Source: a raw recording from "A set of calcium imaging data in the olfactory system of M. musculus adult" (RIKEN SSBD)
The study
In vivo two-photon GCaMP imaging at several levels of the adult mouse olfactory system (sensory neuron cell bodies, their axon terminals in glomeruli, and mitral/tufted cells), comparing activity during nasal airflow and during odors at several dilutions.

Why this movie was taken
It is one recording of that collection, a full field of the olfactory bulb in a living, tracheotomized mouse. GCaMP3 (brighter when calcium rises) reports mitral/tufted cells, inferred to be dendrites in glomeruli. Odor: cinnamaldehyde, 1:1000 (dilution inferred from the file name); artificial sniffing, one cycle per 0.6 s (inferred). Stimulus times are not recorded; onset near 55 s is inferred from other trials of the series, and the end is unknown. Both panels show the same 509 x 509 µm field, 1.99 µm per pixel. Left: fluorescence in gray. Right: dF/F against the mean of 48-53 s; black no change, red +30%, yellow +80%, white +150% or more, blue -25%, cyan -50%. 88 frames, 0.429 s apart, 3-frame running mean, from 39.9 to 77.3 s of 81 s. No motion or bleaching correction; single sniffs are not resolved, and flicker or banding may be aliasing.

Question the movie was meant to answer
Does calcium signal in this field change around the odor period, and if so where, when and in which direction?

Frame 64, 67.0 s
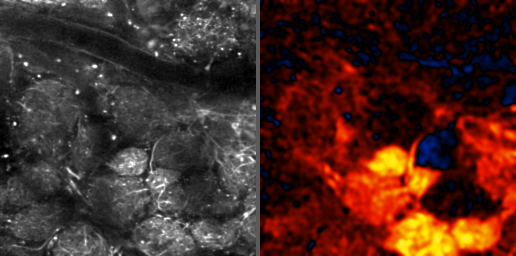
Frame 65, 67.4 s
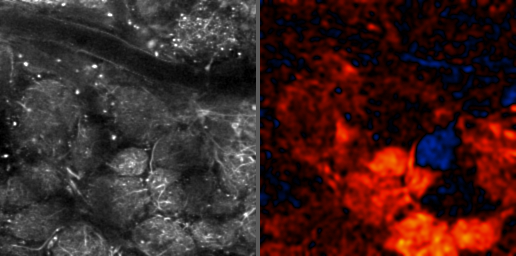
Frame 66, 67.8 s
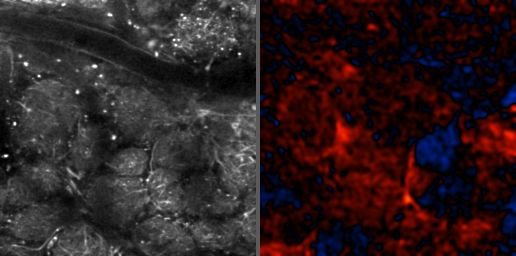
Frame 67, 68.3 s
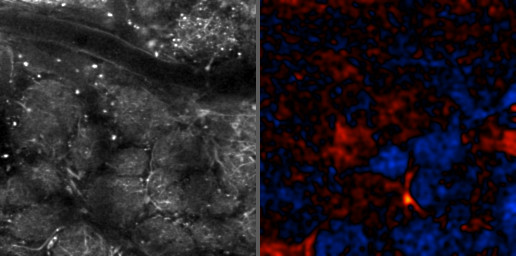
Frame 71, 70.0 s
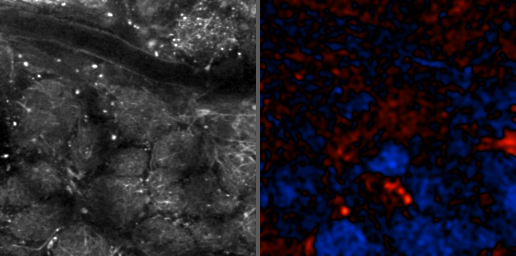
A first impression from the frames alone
After-suppression does not scale with the preceding excitation. Seen: the round bottom-edge tuft responded weakly (about 40% at best, about 15% by 62.7 s), yet undershoots most and longest, to about 14% at 72.1 s and still about 12% at 76.4 s. The bottom-edge pair responded most strongly and undershoots only about 6-10%. The large tuft below the oval one reached about 100% without an equally clear undershoot of the whole tuft. Inference: simple adaptation in proportion to drive would predict the reverse order. The undershoot may instead show how much airflow-driven calcium each glomerulus carried beforehand, or inhibition set by its neighbours.

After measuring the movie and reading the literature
After-odor dip is not scaled to response
After a strong odor ends, 7 of 16 measured spots in a mouse's smell center dip clearly below resting level in both of two trials, and among the 13 excited spots dip depth went with prior airflow-paced pulsing more than with odor response, though slow drift before the odor leaves that link uncertain.

When cinnamaldehyde ends near 67-68 s, 7 of 16 measured glomeruli fall below their pre-odor level by more than any spontaneous pre-odor change, in both trials. As the first reader said, depth does not follow excitation: the round glomerulus, excited 35-39%, fell 16-18%; the bottom-edge pair, excited 128-151%, fell 9-13%; the large tuft, excited about 95%, did not fall. The pattern repeats (r 0.97). It is poor scaling rather than reversal: among 78 pairs of excited glomeruli the more excited dips more in 36, less in 24, and 18 are unresolved. Across all 16 regions, response and dip do correlate (rho about -0.56), and response keeps a secondary effect.

The chief weakness comes first. Fluorescence was already declining before the odor in most of these glomeruli. Baselines taken just before the odor leave the dips of the four named glomeruli in place, but linear extrapolation to the end abolishes a consistent dip in the oval and the pair, leaving round and triangle. The sudden fall at odor end and the later rise of the five named dipping glomeruli argue against such extrapolation, without excluding it.

The reader guessed that prior airflow-driven calcium matters. A 0.6 s sniff sampled every 0.429 s should appear as a 0.664 Hz beat; both movies show 0.66-0.67 Hz. Beat size is stable per glomerulus and, taken from one trial, predicts dip in the other among 13 excited regions (rho -0.65, -0.84), also after allowing for position and response. Against this, the advantage over odor response just misses significance by bootstrap, and the correlation falls to about -0.3 with an extrapolated baseline. The mean beat is smaller after the odor in 6 of 6 dipping, beat-bearing glomeruli, strictly so in both trials only in the oval. The one non-excited beat-bearing glomerulus keeps its beat and has no sustained dip. Triangle and rightbig fit poorly.

The favoured reading is that participating glomeruli respond less to plain airflow for some seconds, so the dip is missing background activity. That is inference. Sensory adaptation and lasting inhibition cannot be separated, indicator nonlinearity may shrink the beat, and the sniff period is itself inferred. The sample is one field, one animal, two trials.

Post-odor suppression of activated glomeruli is published (PMC13066794), as are strength-independent habituation (PMC4585128) and airflow-dependent basal maps (PMC13116878). Only the candidate link to prior sniff modulation was not found in print, and the probable source paper could not be read. The 28 Hz strips in this collection, and trials with airflow stopped at odor end, would decide.

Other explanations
1. Sensory-neuron adaptation as cause of the loss (about 35%). For: blue spared; PMC4585128 reports peripheral habituation whose relative size does not depend on response strength. Against: weakly excited leftmid and leftlow2 lose beat too, needing strong hidden input; input not imaged. Rivals 1 and 2 are alternative causes, not exclusive of the main reading.
2. Bulbar inhibition or output adaptation outlasting the odor (about 30%). For: PMC8474650 finds output adapts more than input. Against: blue, among strong responders, has no sustained dip, though it dips briefly by 13-17% near 68-69 s.
3. Continuation of the pre-odor decline (about 20% as a major contributor). For: a check extrapolation. Against: the drop is abrupt at odor end, round and triangle survive it, and the deepest dippers recover.
4. Strict proportionality to odor response: rejected as sole factor (6-7% of variance in excited ROIs), but a secondary contributor.
5. Global change of airflow after the odor (about 10%): blue keeping its beat argues against.
6. Offset, haze, motion, bleaching (<5% for the 7 clear dips): checks.

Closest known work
Nearest: PMC13066794 (passages read): mouse glomerular dendrite imaging; ON and OFF responses anticorrelated, ON-responding glomeruli suppressed for seconds after odor. Same: persistent post-odor suppression. Differs: the passages read do not test dip depth against prior sniff modulation. Left as new: only the candidate link between dip depth and prior sniff-rate beat, in one field.
PMC4585128 (passages read): 30 s odor habituates later responses, attributed to sensory neurons, proportion independent of strength; does not test resting sniff activity.
PMC13116878 (passages read): basal activity is glomerulus-specific and partly airflow-driven; no post-odor dip in the passages read.
PMC8474650 (passages read): mitral/tufted output adapts more than input; repeated pulses.
PMC8059884 (passages read): mitral/tufted suppression usually accompanies reduced glutamate drive, mainly during odor.
PMC3610170, PMC5719977, PMC11908152, PMC7335155 opened: background. PMC4219419, PMC8275716 opened, no matching passage.

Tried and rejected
Resting brightness as predictor: n.s. (rho -0.2 to -0.5). Slow pre-odor fluctuation: poorly repeatable (0.43). Control bands 0.45 and 0.90 Hz: weaker. First-frame level as a sign of an airflow switch: does not predict dip. Row position: correlates with dip (-0.42 to -0.69) but does not remove the beat link in excited ROIs (partial -0.72, -0.85).
Could processing have produced it? The 3-frame mean lowers a 0.664 Hz beat to about one fifth (calculated) but equally in all ROIs, so it cannot rank them; 0.429 s sampling creates the beat by aliasing, so its true frequency is not proven. Fixed contrast and gamma were inverted and saturated pixels dropped. The excerpt ends at 77.3 s, hiding full recovery, and starts at 39.9 s, leaving the pre-odor trend ambiguous; this is the main way the excerpt could inflate dips.

